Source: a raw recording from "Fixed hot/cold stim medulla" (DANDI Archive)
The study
Two-photon calcium imaging of live larval zebrafish while the water flowing past them is warmed and cooled, asking how medulla (hindbrain) neurons represent hot and cold. Optical planes were recorded one after another, each during its own run of a similar sequence of about 18 min.

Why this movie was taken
It is one plane (index 1) of fish 71, 6 days post fertilisation, nac -/-; Elavl3-H2B:GCaMP6s, aimed at the medulla; neighbouring regions may be included. The subject id also says "vglut", but no second marker is listed or shown. Single grey panel: each small spot is a neuronal nucleus, brighter when its neuron is active. 171 frames, 0-1068 s, each a 6.3 s average of 15 raw frames, so faster events are blurred; 0.893 µm pixels, field about 400 µm. Lightly smoothed, fixed contrast, no motion or bleaching correction; focus can drift, speckle is photon noise, orientation may be rotated or mirrored. Approximate temperatures (°C): 24.8 at start; cooling 50-87 s to 21.1; warming 87-118 s to 24.5, 146-178 s to 29.0, 201-229 s to 31.9; cooling 339-429 s to 21.9, drifting to 19.8 by 509 s; warming 509-553 s to 23.8, 639-675 s to 29.9; cooling 754-817 s to 26.8, 888-939 s to 21.2; warming 978-1023 s to 26.6. Not selected for content; may be uneventful.

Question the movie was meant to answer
Do any nuclei change brightness with water temperature, and if so which, where and when?

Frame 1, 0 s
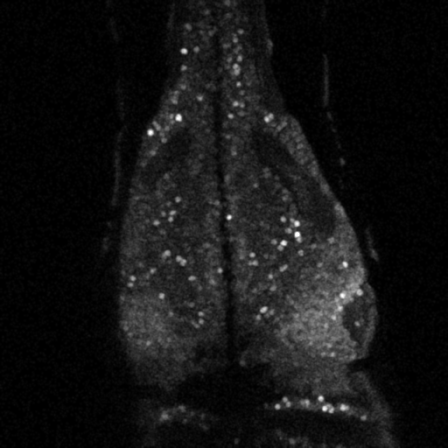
The hindbrain of a 6-day-old zebrafish is captured here at rest in roughly 25 °C water, before any temperature step. Medulla neurons lie on either side of a dark midline, narrowing tail-ward toward the spinal cord. At the wide, head-ward end, the densely packed, diffusely labelled lateral fields are probably cerebellar granule cells, and the row of nuclei beyond the dark gap probably belongs to the midbrain tectum. Nucleus-poor patches are likely neuropil, which a histone-tethered sensor leaves unlabelled. One side shows more of the lateral fields, so the plane is probably tilted.

Spiking lets calcium into the neuron and its nucleus, where GCaMP6s brightens and fades over seconds. In other work, trigeminal and somatosensory neurons carry skin temperature to the hindbrain, where some cells track the level and others its rate of change, biasing swimming. The coming cooling and warming should separate these from temperature-indifferent cells.

At this moment most nuclei are dim, while a sparse set is bright: a lateral cluster mid-medulla, roughly paired groups at the tapering shoulders, and tectal-row cells. These may be tonically active or simply express more sensor; one frame cannot distinguish these or reveal thermal tuning.

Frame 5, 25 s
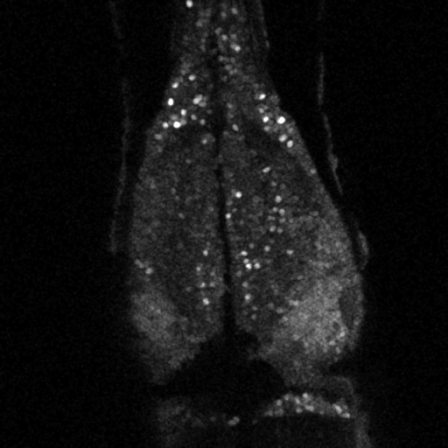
The water is still near 24.8 °C, so no thermal response is expected yet, and most of the change here comes from the imaging plane moving through the hindbrain rather than from neurons changing their firing. The tissue outline itself changes: the medulla narrows, the nucleus-poor shoulder patches shrink, and the gap in front of the hindbrain opens into a wide wedge, which activity cannot do. The shift is largest in the first 13 s and then slows, probably as the sample or focus settles. Many nuclei bright at 0 s have therefore left the plane and others have entered it.

Between 19 and 25 s the anatomy matches better. The paired shoulder groups stay bright in place, which fits tonic firing or high sensor expression, while a few mid-medulla lateral nuclei dim and a small cluster beside the midline brightens. That could be spontaneous activity, but residual drift could also explain it. The first frame is a poor baseline for the cooling that starts at 50 s.

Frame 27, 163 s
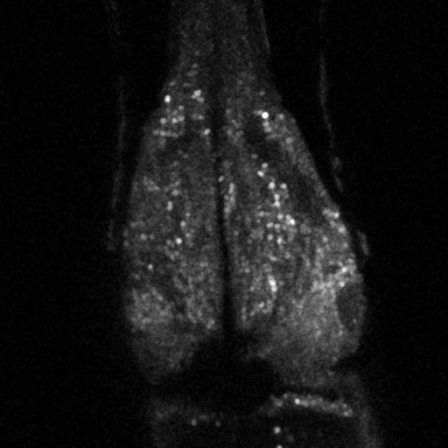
Cooling switches on a dense set of head-ward neurons. The larger putative granule-cell field fills with bright nuclei from about 50 s, gains roughly a fifth in brightness by 88-94 s, when the water is near 21 °C, and is diffuse again by 107 s as the water rewarms. One nucleus in the medulla's rostral part, on the side with the smaller lateral field, is faint at 44 s, fully bright at 50 s as cooling starts, holds through 94 s and is nearly gone by 107 s. A nucleus just tail-ward of it climbs more gradually between 50 and 75 s, and a third, further head-ward, joins at 82-94 s; both fall with it. The tissue outline stays nearly fixed, so calcium influx driven by cold or cooling is the likeliest cause, though one trial cannot exclude spontaneous firing. The opposite side's mid-medulla cluster is bright in both cooling and rewarming, so it shows no clear thermal preference.

From 126 to 157 s, before and early in the next warming, that column lengthens and rostral nuclei near the midline brighten while spinal-ward nuclei thin out, so a change of depth may contribute.

At 163 s, during warming toward 29 °C, many nuclei look streaked. The brain has moved, perhaps because heat provoked swimming, so newly bright nuclei here cannot be called heat-responsive.

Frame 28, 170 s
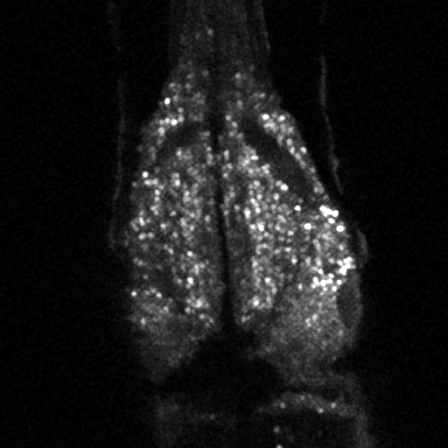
Hundreds of hindbrain neurons on both sides now appear active within about 6 s, as the water nears 29 °C. Bright nuclei fill the medulla from its head-ward end to the spinal taper, and the lateral cluster bordering the larger putative granule-cell field is brightest. The response is not uniform: a strip beside the midline stays dim, most of the granule-cell field changes little, and the tectal row dims, so this is not a general gain in signal.

The most likely cause is widespread calcium influx. Heat may drive it directly through sensory pathways, but the movement at 163 s suggests a swim or struggle, whose motor and arousal signals could recruit the same cells. The plane has also shifted in part: the neuropil patches are reshaped and sharper, though several shoulder nuclei persist in place. Some newly bright nuclei may therefore be new to the plane. Whether the brightness persists in warm water or decays over seconds should help separate these.

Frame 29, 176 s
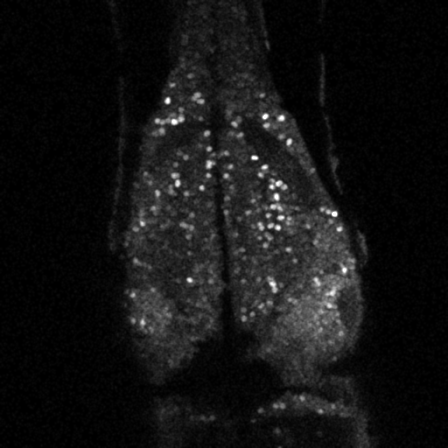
Most hindbrain neurons bright at 170 s are dim by 176 s, even though the water is still warming to about 29 °C, so the broad brightening does not track the level of warmth. The burst neurons keep about a quarter of their added brightness and lose the rest over the following frames, as expected when calcium and the sensor relax after brief firing linked to swimming or arousal. The fall is steep, and the arrangement of the medulla has also changed in part since before the movement, so some of the loss may come from the brain settling to a slightly different depth.

The shoulder nuclei match their arrangement before the movement, so they are probably tonically active or strongly expressing, and a large lasting displacement there is unlikely. Along the larger putative granule-cell field, a few nuclei beside the dark oval patch stay moderately bright while the rest of the burst's lateral cluster fades.

A compact mid-medulla group on the larger-field side stands out, resembling the cluster seen during cooling and rewarming; it still shows no clear thermal preference.

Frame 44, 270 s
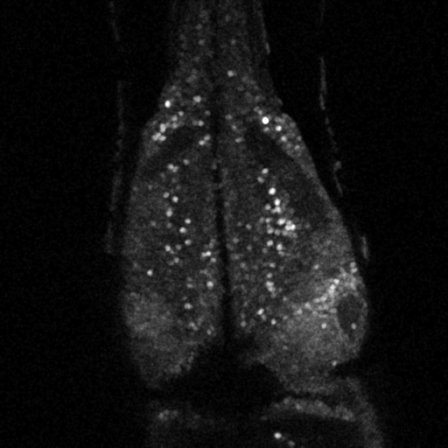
Neurons in both putative granule-cell fields become active in hot water, and this is the best heat-linked candidate so far. In the smaller field, and at the larger field's tail-ward margin beside a dark oval patch, individual nuclei already stand out at 182-201 s while the water holds near 29 °C. They look weaker in a blurred frame at 207 s, then both groups intensify by 214-226 s during warming to about 32 °C. They are strong to 239-251 s and weak by 258-264 s, although the water is still near 32 °C. The rest of the larger field, including the rostral part that filled during cooling, stays mostly diffuse, so different cells within the same field respond now.

Shoulder and mid-medulla nuclei keep nearly the same arrangement at 188 and 226 s, so drift explains this rise less easily than a response of cells that are driven by warming and then adapt. Swimming or arousal signals could still produce it.

By 270 s the smaller field is diffuse, while the larger field's margin remains moderately bright. Spinal-ward nuclei appear and the tectal border is reshaped, so a plane shift probably exaggerates the decline and may explain newly bright nuclei near the midline.

The mid-medulla column on the larger-field side stays bright throughout, now with a conspicuous nucleus at its lateral edge, consistent with tonic activity, strong expression or some preference for warmth.

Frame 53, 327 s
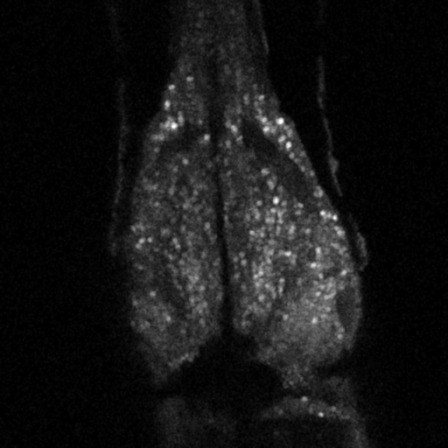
In hot water drifting slowly from about 32 to 30.5 °C, the hindbrain stays fairly steady from 276 to 314 s, then changes abruptly by 327 s. During the steady stretch, the mid-medulla column on the larger-field side and the shoulder nuclei persist, which fits tonic firing or strong expression. Several bright nuclei on the opposite side fade, and so does the active edge of the larger putative granule-cell field; partial adaptation to heat, the slight fall in temperature or slow drift could explain these.

At 327 s, many medulla neurons on both sides brighten moderately, but they are streaked along the head-tail axis, the column is blurred and spinal-ward nuclei are faint. The fish probably moved during this average, and the broad rise on both sides suggests that swim- or arousal-linked calcium influx came with it; some cells may also be new to the plane.

The event resembles the 163-170 s one but comes without a warming step, which weakens a direct warming response as the cause of that flash. Sustained heat could still provoke such movements.

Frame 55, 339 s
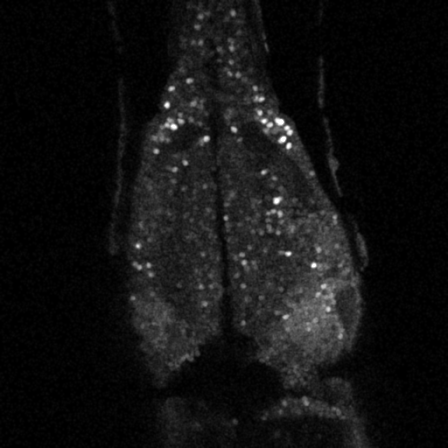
The broad activity peaks and then ends before the water cools, so its decline cannot be a cold response. At 333 s the streaks have gone, and medulla neurons on both sides show as separate bright nuclei in much the same pattern as in the 170 s flash, with the granule-cell fields again largely spared. This favours a real, repeatable burst of firing over cells merely displaced into the plane.

Six seconds later, just as cooling is due to start, the burst neurons have lost about four fifths of their added brightness. Shoulder neurons keep both their brightness and their arrangement from before the event, so calcium decay after brief swim- or arousal-linked firing in persistently hot water probably explains most of the fall. A pair at the lateral edge, bright at 327 and 333 s, fades with the rest.

A lasting depth change accompanies it: spinal-ward nuclei, faint before the movement, become clear by 339 s, so some losses in the medulla are probably anatomical.

The mid-medulla column's brightest nucleus persists, while the conspicuous nucleus at its lateral edge is now dim.

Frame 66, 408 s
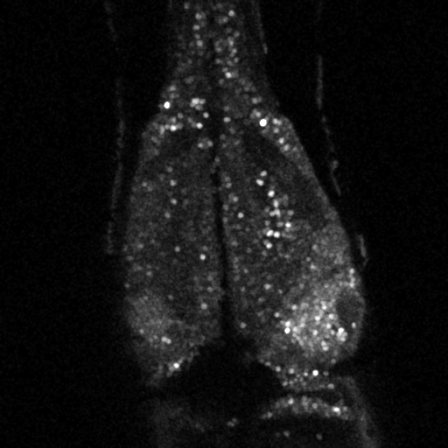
Two waves of activity accompany cooling from about 30 °C toward 24 °C. By 352 s, head-ward neurons flanking the midline and a lateral group tail-ward of the larger putative granule-cell field have brightened, with further midline neurons on the larger-field side peaking at 371-383 s. They largely persist to 383 s in nearly stable anatomy, so cooling-linked calcium influx is plausible. These are not the rostral cells of the first cooling: the strongest, beside the midline on the smaller-field side, lies about 20 µm from the nucleus that dominated then, and that nucleus stays dim here through 408 s. Most of the midline neurons fade between 396 and 408 s, near 25 °C, although cooling continues, as adapting cells or cells tuned to leaving hot water might.

The core of the larger putative granule-cell field brightens later, from 383 s at about 26 °C, holding many bright nuclei by 396 and 408 s. It is the part that filled in the first cooling rather than the tail-ward margin active in hot water, so a cold response is becoming likely.

Nuclei also appear along the tectal border and the spinal-ward set stays prominent, so slow drift probably contributes to some late gains and losses, including the stronger mid-medulla column.

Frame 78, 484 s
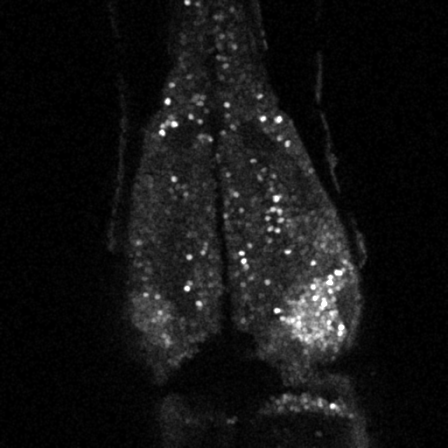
Neurons in the larger putative granule-cell field stay strongly active as fast cooling ends near 22 °C and the water drifts toward 20 °C. The field's core is about 1.6 times brighter than in hot water by 421-433 s and only slightly weaker at 484 s, which fits sustained cold input, with mild adaptation, better than a response to cooling rate or one brief swim burst. The smaller field responds too: it brightens from about 400 s, peaks near 446 s and then declines, still above its earlier level at 484 s.

Three rostral nuclei on the smaller-field side join between 408 and 427 s and stay bright to 484 s. They occupy the same places as the three active in the first cooling, and the strongest rises just as abruptly, so this is a recurring response by what are probably the same cells. A pair across the midline emerges only by 471-484 s.

Slow drift continues: the hindbrain's head-ward edge recedes, nuclei bordering the tectal gap disappear and spinal-ward nuclei fade. The field remains near its brightest at 459-471 s while spinal-ward nuclei are sparse, and it was diffuse at 346-371 s when they were prominent, so depth alone does not account for its activity. The late pair and rearranged mid-medulla column may still be cells newly in plane.

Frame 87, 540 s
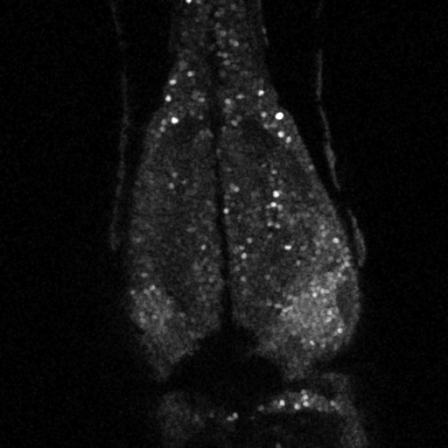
Neurons in the larger putative granule-cell field lose activity soon after warming begins, having held it through the coldest water. The field stays packed with bright nuclei to 515 s, has lost about half its added brightness by 528 s and is much fainter at 540 s, though many of its nuclei are still distinguishable. The three rostral cold-candidate nuclei on the smaller-field side and the bright nucleus at the field's inner edge are still strong at 521 s, weaker at 528 s and largely lost by 540 s.

This timing suggests withdrawal of cold drive or warming-evoked inhibition. The half-way loss comes near 21.5 °C, whereas the field was already half active at about 25 °C during cooling. Sensor delay would shift these points the other way, so pure cold-level coding, the simplest reading of the sustained activity, is not enough; direction, history or adaptation seems to matter.

Shoulder nuclei persist. The smaller field dims in parallel and the medulla as a whole darkens slightly, so part of the loss is general, but the larger field falls several times more than the medulla. The tissue shifts slightly spinal-ward and tectal nuclei change, so depth drift probably exaggerates the decline. The pair across the midline weakens by 515 s, making it less clearly warming-linked.

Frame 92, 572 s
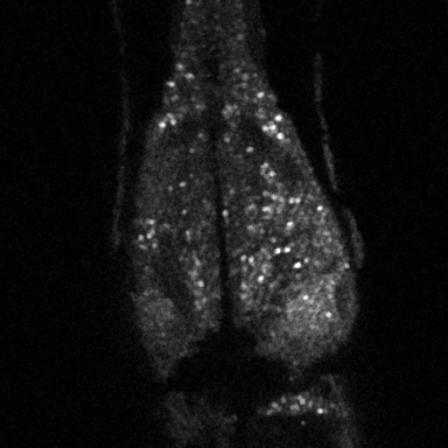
A few medulla neurons on the larger-field side become active late in warming and stay bright after the water settles near 24 °C. One beside the midline is bright by 547 s, and a lateral one climbs from barely visible at 540 s to strong by 559 s; a third, further head-ward, stands out by 565 s. The shoulder nuclei and the mid-medulla column hold their arrangement to 565 s, so real calcium influx is likely. Release from cold-driven inhibition or a preference for milder water could explain it, as could spontaneous firing. The larger putative granule-cell field, meanwhile, fades to mostly diffuse.

At 572 s, many neurons on both sides brighten within one frame, including strips flanking the midline and a lateral cluster on the smaller-field side that was faint at 565 s. No temperature step is under way. Spinal-ward nuclei blur away and shoulder nuclei rearrange, as in the 170 s flash, so a swim with arousal-linked firing plus a depth shift is probable.

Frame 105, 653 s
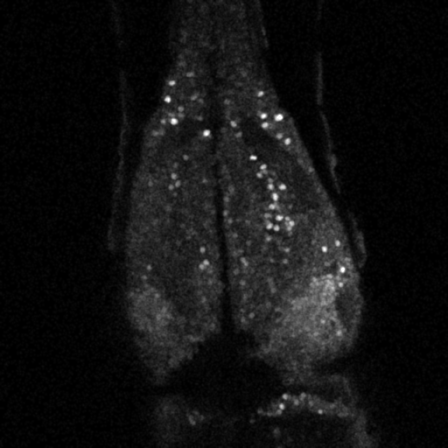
The burst that began at 572 s peaks at 578 s, when streaking has gone and many medulla neurons, mostly on the larger-field side, stand out as sharp bright nuclei; the granule-cell fields stay diffuse. Most have faded by 584-597 s while shoulder nuclei return to their earlier arrangement, as brief swim- or arousal-linked firing would predict. The water only drifts from about 24 to 25 °C until 639 s, so no temperature step explains it.

The hindbrain then settles to sparse activity. A cluster at the larger putative granule-cell field's tail-ward edge fires around 584 s and is gone by 591 s; several nuclei on its inner edge stand out at 616 s. These look spontaneous or swim-linked. Two strong lateral nuclei persist to 616 s, but the head-ward one fades by 628 s, before warming, which weakens the mild-water preference suggested at 572 s.

At 641 s, as warming starts, midline strips and the smaller-field side's lateral cluster brighten again, more weakly than at 572 s. Motor- or arousal-linked calcium influx is plausible, though a brief displacement could be averaged in. By 653 s the shoulders, column and tectal row are rearranged: the plane has shifted, so the longer column is not evidence of heat activation.

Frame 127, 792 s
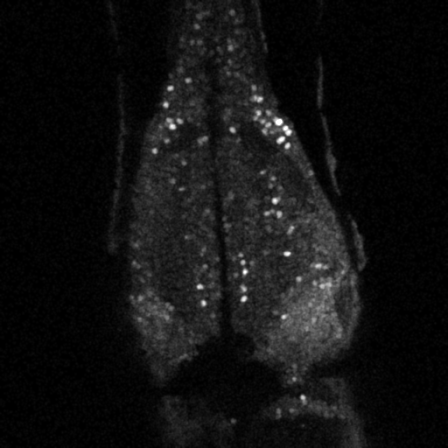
Hot water and the start of cooling engage different medulla neurons. By 666-678 s, as warming ends near 30 °C, a head-ward extension of the mid-medulla column brightens on the larger-field side, and the nucleus at the column's lateral margin becomes strong. That nucleus is bright through 766 s, apart from a streaked frame at 748 s, and faint by 792 s. A nucleus in the same place was also bright through much of the first hot period, so a warm preference withdrawn by cooling is plausible, though it was active in part of the 339 s cooling too.

The larger putative granule-cell field's tail-ward margin lights up by 666 s, during warming, and a cluster in the smaller field by 691-697 s; the smaller-field cluster lasts to about 766 s and is gone by 792 s. Both groups were also active in the first hot period, again for only about a minute or more, which favours adapting heat-linked input, though swimming or drift could mimic it.

By 785-792 s, with the water near 28 °C, a string of rostral nuclei flanking the midline on the larger-field side and a pair opposite have brightened. The pair and at least one cell of the string occupy the places active early in the 339 s cooling, favouring sensitivity to falling temperature over absolute cold. Emerging spinal-ward nuclei show that drift contributes.

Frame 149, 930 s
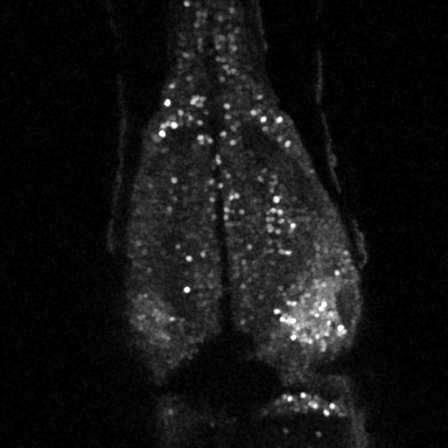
Neurons in the larger putative granule-cell field respond strongly to cooling into the low 20s, but not to the milder cooling before it. The field stays mostly diffuse while the water drifts from about 27 to 25 °C, fills with bright nuclei by 905-917 s, near 23 °C, and is packed at 930 s, near 22 °C. Two rostral nuclei on the smaller-field side rise in parallel, one abruptly by 905 s and its tail-ward neighbour more gradually, at the places of the earlier cold candidates. This third occurrence strengthens cold-driven calcium influx over chance swimming. The smaller field brightens only modestly.

The nuclei flanking the midline behave differently. The string and the pair opposite weaken from about 817 s, recover partly around 842-861 s as the water drifts down, and are faint by 886 s, near 25 °C. They stay faint during the following fast cooling, apart from a brief weaker return of one in the string. Since they also faded near 25 °C in the 339 s cooling and were dim in the first, which began at about that temperature, they seem tuned to leaving hot water rather than to rate or cold alone.

Shoulder nuclei largely hold from 886 to 930 s, but growing numbers of spinal-ward and mid-medulla midline nuclei indicate slow drift. The longer column and brighter tectal row are therefore less certain cold responses.

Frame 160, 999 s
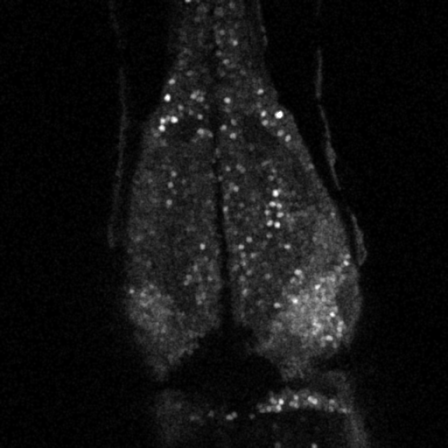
Neurons in the larger putative granule-cell field hold their activity through the cold near 20-21 °C, then lose much of it soon after rewarming begins. The field stays packed with bright nuclei from 930 to 980 s, is still strong at 986 s, but has lost more than half its added brightness by 999 s, when several nuclei still stand out. Two bright rostral nuclei on the smaller-field side persist through 986 s, joined at 942 s by a third, further head-ward; all three weaken at 992 s and are largely lost by 999-1005 s, as is the bright nucleus at the field's inner edge.

This repeats the 528-540 s loss, strengthening the case for cold-sustained drive that warming withdraws or inhibits. The half-way loss comes near 22 °C, close to the temperature at which the field half filled during this cooling, so history matters less here than in the previous trial.

Shoulder nuclei and the column core persist, and the rest of the medulla dims only slightly, so the loss is largely selective. However, the tissue slides slightly spinal-ward by 999 s, spinal-ward nuclei dim and the tectal row rearranges, so a depth shift probably exaggerates the fall.

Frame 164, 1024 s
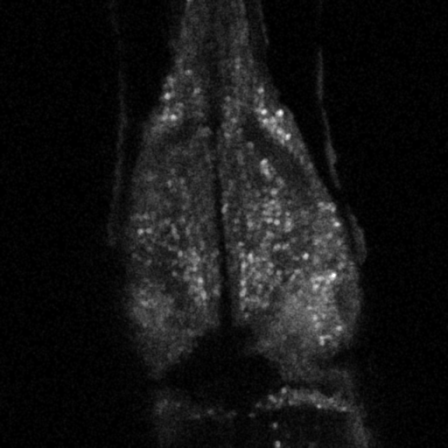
Neurons in the larger putative granule-cell field keep losing activity as the water warms, until a sudden, widespread event at 1024 s. The field still holds several bright nuclei at 999 s and is mostly diffuse only by 1011 s, near 24-25 °C, the temperature at which it began to fill on cooling. This trial therefore fits a cold-level response fairly well, without the clear lag seen when the field emptied at 528-540 s.

At 1011 s, a nucleus beside the mid-medulla column and several rostral cells brighten, but most weaken by 1018 s. Spinal-ward nuclei sharpen and fade in step, so a brief depth shift probably contributes.

At 1024 s, as warming ends, many medulla neurons on both sides and lateral cells brighten, while spinal-ward nuclei blur away. Since similar flashes occurred without a temperature step, a swim with arousal-linked firing, plus displacement, remains likelier than direct heat coding.

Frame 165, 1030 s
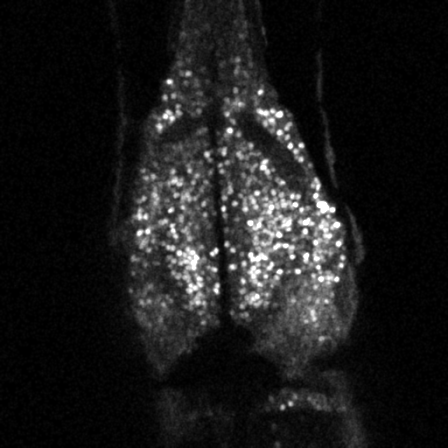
Hundreds of hindbrain neurons on both sides now appear strongly active, just after warming ended near 26.6 °C. The event begun at 1024 s has grown sharply: bright nuclei fill the medulla from the rostral midline groups to the shoulders, densest in the mid-medulla and lateral margin of the larger-field side. Several landmarks, including the head-ward groups flanking the midline, the top of the mid-medulla column and a lateral pair on the smaller-field side, brighten roughly in place, so much of this is probably real calcium influx. The pattern overlaps strongly with the bursts at 170 and 333 s, as though one population is recruited each time. Blur followed by brightening, as in those events, fits a swim or struggle whose motor and arousal signals reach slow nuclear GCaMP6s seconds later.

The recruitment is selective: the granule-cell fields stay mostly diffuse, and the tectal row dims. However, sharper neuropil patches and a reshaped head-ward edge show displacement too. Two of these three bursts came during or just after warming, but the 333 s one did not, so warming may provoke such bouts while heat coding remains unproven.

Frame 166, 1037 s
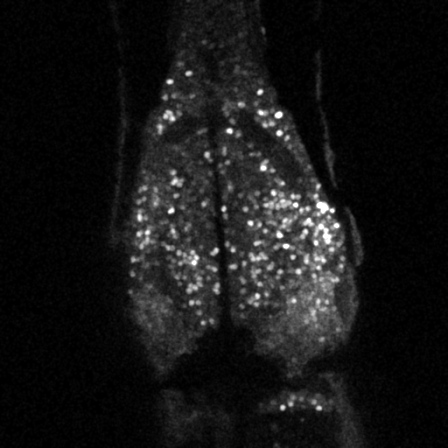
The widespread burst is already subsiding, and calcium decay is probably the main cause. Most medulla neurons on both sides dim between 1030 and 1037 s, keeping on average about 70% of their added brightness, and many remain recognisable in place: nuclei flanking the midline, paired cells near the neuropil patches and the group on the smaller-field side's rostral medulla. This fall is gentler than the one between 170 and 176 s, perhaps because firing lasted longer this time. With warming over by 1023 s and no cooling listed, the decline does not track temperature level, supporting swim- or arousal-linked firing, possibly triggered by warming.

The decay is uneven. Lateral neurons bordering the larger putative granule-cell field stay strongly bright, so they may fire longer or have been driven harder. In contrast, the string of nuclei running from the larger-field shoulder along the neuropil nearly disappears, so a small depth shift may also contribute.

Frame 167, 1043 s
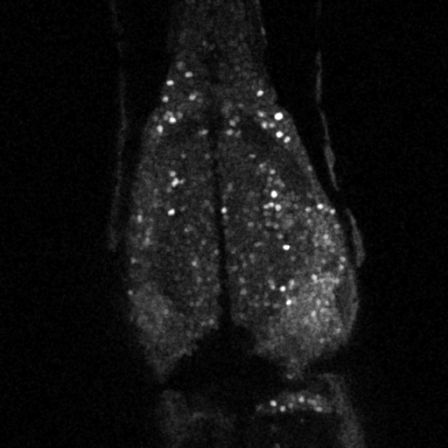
The widespread burst ends: within another 6 s most medulla neurons on both sides return to near baseline, although no cooling is listed and the water should still be near 26.6 °C. By 1043 s the burst neurons keep less than a tenth of their added brightness. A fall over about 13 s from the 1030 s peak fits calcium clearing after brief swim- or arousal-linked firing, not a code for sustained warmth.

The lateral neurons bordering the larger putative granule-cell field also lose most of their brightness, so any extra firing I inferred at 1037 s was short. The pace resembles the end of the 170 and 333 s bursts and needs no displacement, though slightly rearranged shoulder and tectal nuclei mean that a small depth shift may add to it.

Neurons that stay bright in place include many shoulder cells, two small groups on the smaller-field side, one beside the midline and several in and near the mid-medulla column, consistent with tonic activity or strong expression. Both granule-cell fields stay largely diffuse, as expected without cold drive.

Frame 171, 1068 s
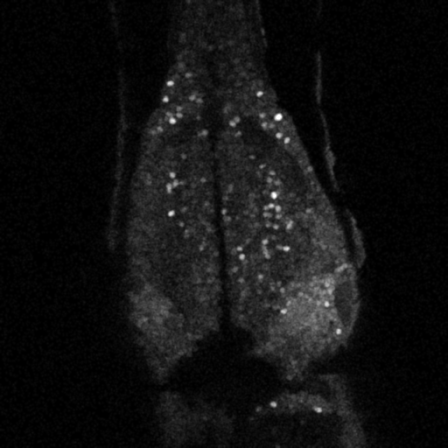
After the burst, a few medulla neurons on the larger-field side fire on their own schedule, with the water still near 26.7 °C. A nucleus lateral of the mid-medulla column's head-ward end appears by 1055 s, peaks at 1062 s and is weak by 1068 s; neighbours beside a persistently bright nucleus also rise by 1062 s. Their nearby landmarks hold position, so brief calcium influx is likely. The first lies where a nucleus was bright in both hot periods, so it may be a warm-preferring cell, but so short an event in steady water looks spontaneous or swim-linked and weakens a simple code for warmth. Lateral neurons near the larger field had mostly faded by 1049 s, completing the burst's decay.

By 1068 s, the tectal row loses most bright nuclei and the patch beside the larger field is more sharply outlined, so slow depth drift may contribute to late gains and losses, including the pair emerging near the midline.

That field stays largely diffuse. Across the recording, its activation in all three coolings into the low 20s and its loss on each rewarming remain the strongest thermal evidence; direct cold coding is likely but unproven.

